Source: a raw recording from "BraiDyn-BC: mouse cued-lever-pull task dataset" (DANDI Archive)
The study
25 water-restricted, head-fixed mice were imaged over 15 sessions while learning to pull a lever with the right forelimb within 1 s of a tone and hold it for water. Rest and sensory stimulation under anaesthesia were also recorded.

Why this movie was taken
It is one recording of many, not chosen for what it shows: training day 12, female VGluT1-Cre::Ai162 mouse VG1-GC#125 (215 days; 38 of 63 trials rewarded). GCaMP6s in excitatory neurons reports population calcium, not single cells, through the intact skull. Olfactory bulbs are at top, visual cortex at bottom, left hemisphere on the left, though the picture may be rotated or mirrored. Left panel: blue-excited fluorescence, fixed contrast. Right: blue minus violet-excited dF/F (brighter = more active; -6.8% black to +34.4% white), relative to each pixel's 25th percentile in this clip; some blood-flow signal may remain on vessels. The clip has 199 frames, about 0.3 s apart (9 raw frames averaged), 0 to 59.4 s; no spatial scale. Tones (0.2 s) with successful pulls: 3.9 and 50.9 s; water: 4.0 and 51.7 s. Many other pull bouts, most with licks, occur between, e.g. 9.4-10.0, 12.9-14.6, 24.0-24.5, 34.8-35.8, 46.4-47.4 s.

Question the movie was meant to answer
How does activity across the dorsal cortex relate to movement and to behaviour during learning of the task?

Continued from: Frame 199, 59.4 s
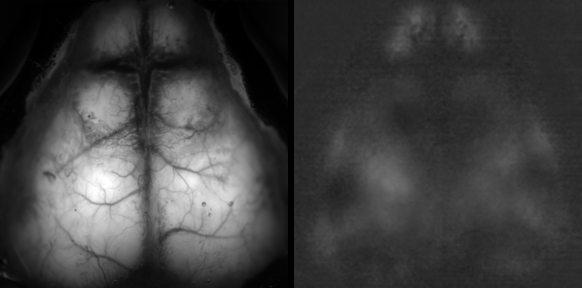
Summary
VGluT1 neurons of the dorsal cortex work as linked regional networks that move the mouse between rest, action and body feedback. Many cycles begin with a somatosensory lull (3.3, 12.3, 23.4, 34.2 s). Frontal motor and lateral, probably face, cortex then activate bilaterally as a pull starts: averaged over 16 recorded pull onsets, frontal calcium jumps from about 1% to 13% within 0.3 s, and limb and trunk somatosensory cortex peaks near 10% some 0.6-0.9 s after onset. Frontal calcium can also persist late in a bout (35.7 s). The sequence occurs with or without tone and water.

The largest frontal-lateral surges come with short uncued pulls (16.2, 20.1, 21.6, 27.3 s), but one of 25% has no recorded pull or lick (44.7-45.0 s). All are present in the blue-excited fluorescence itself, with little change in the violet-excited reference, so they are mainly calcium. Other states are led by retrosplenial (26.4 s), left limb (43.2 s) or visual cortex (58.2 s). Activity is nearly symmetric, probably through callosal and shared inputs, but local asymmetries, clearest in visual cortex (21.3 s) and also seen at 22.5 and 43.2 s, show that hemispheres can separate. The olfactory bulbs are usually low during pulls and rebound about 1.5 s after pull onset.

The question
The movie answers the movement part partly and the learning part not at all. Frontal activation at pull onset and bilateral somatosensory activation after it are the consistent pairing, fitting command and body feedback. Frontal size does not measure pulling: it is about 10% at the 24.0-24.5 s bout, 28% at one brief pull (21.6 s), and 25% without any (45.0 s); a resting recording of the same mouse, without pulls or licks, also has frontal surges above 20%. A dependable left-hemisphere signature of the right-limb pull is absent. Tone, pull and water nearly coincide at 3.9-4.0 s. In the second trial the pull starts 0.8 s after the tone, and no clear tone response appears between them, but only two trials are rewarded. One session cannot show change with learning; that needs many aligned trials across days.

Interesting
1. The olfactory bulbs switch between strong activity (15.9, 48.6 s) and silence (3.0, 44.4 s) within about a second. They tend to fall during pulling and licking and rise afterwards, also in another session of this mouse, with exceptions (20.1, 55.8 s). Sniff-linked mitral and tufted cell drive is plausible; in other awake mice these cells follow sniff timing (PMC3610170). I am confident of the switching, less so of its cause. Nasal airflow recording with controlled odours would test this.

2. Large frontal-lateral surges accompany some short pulls but not others of similar length, and one occurs in apparent stillness (45.0 s). They could be forceful or aborted orofacial or limb acts, arousal bursts or, less likely, abnormal synchronous discharges, which in some other GCaMP6 lines are also bilateral and frontal-lateral but were rare or absent in VGluT1-driven lines (PMC5604087). Face video, lever force and local field potentials would distinguish these.

3. Retrosplenial or visual cortex leads while somatosensory cortex is lower shortly before pulls (9.3, 26.4, 30.6, 42.0, 58.2 s), then frontal and limb activity follows. This could be a preparatory state; in other mice widefield activity in several areas predicts self-initiated pulls seconds ahead (PMC9671502). A similar state at 50.4 s is followed by a pull only 1.3 s later, after the tone, so I am moderately sure of the pattern and unsure of its role. Pupil and body video, then retrosplenial silencing, would test it.

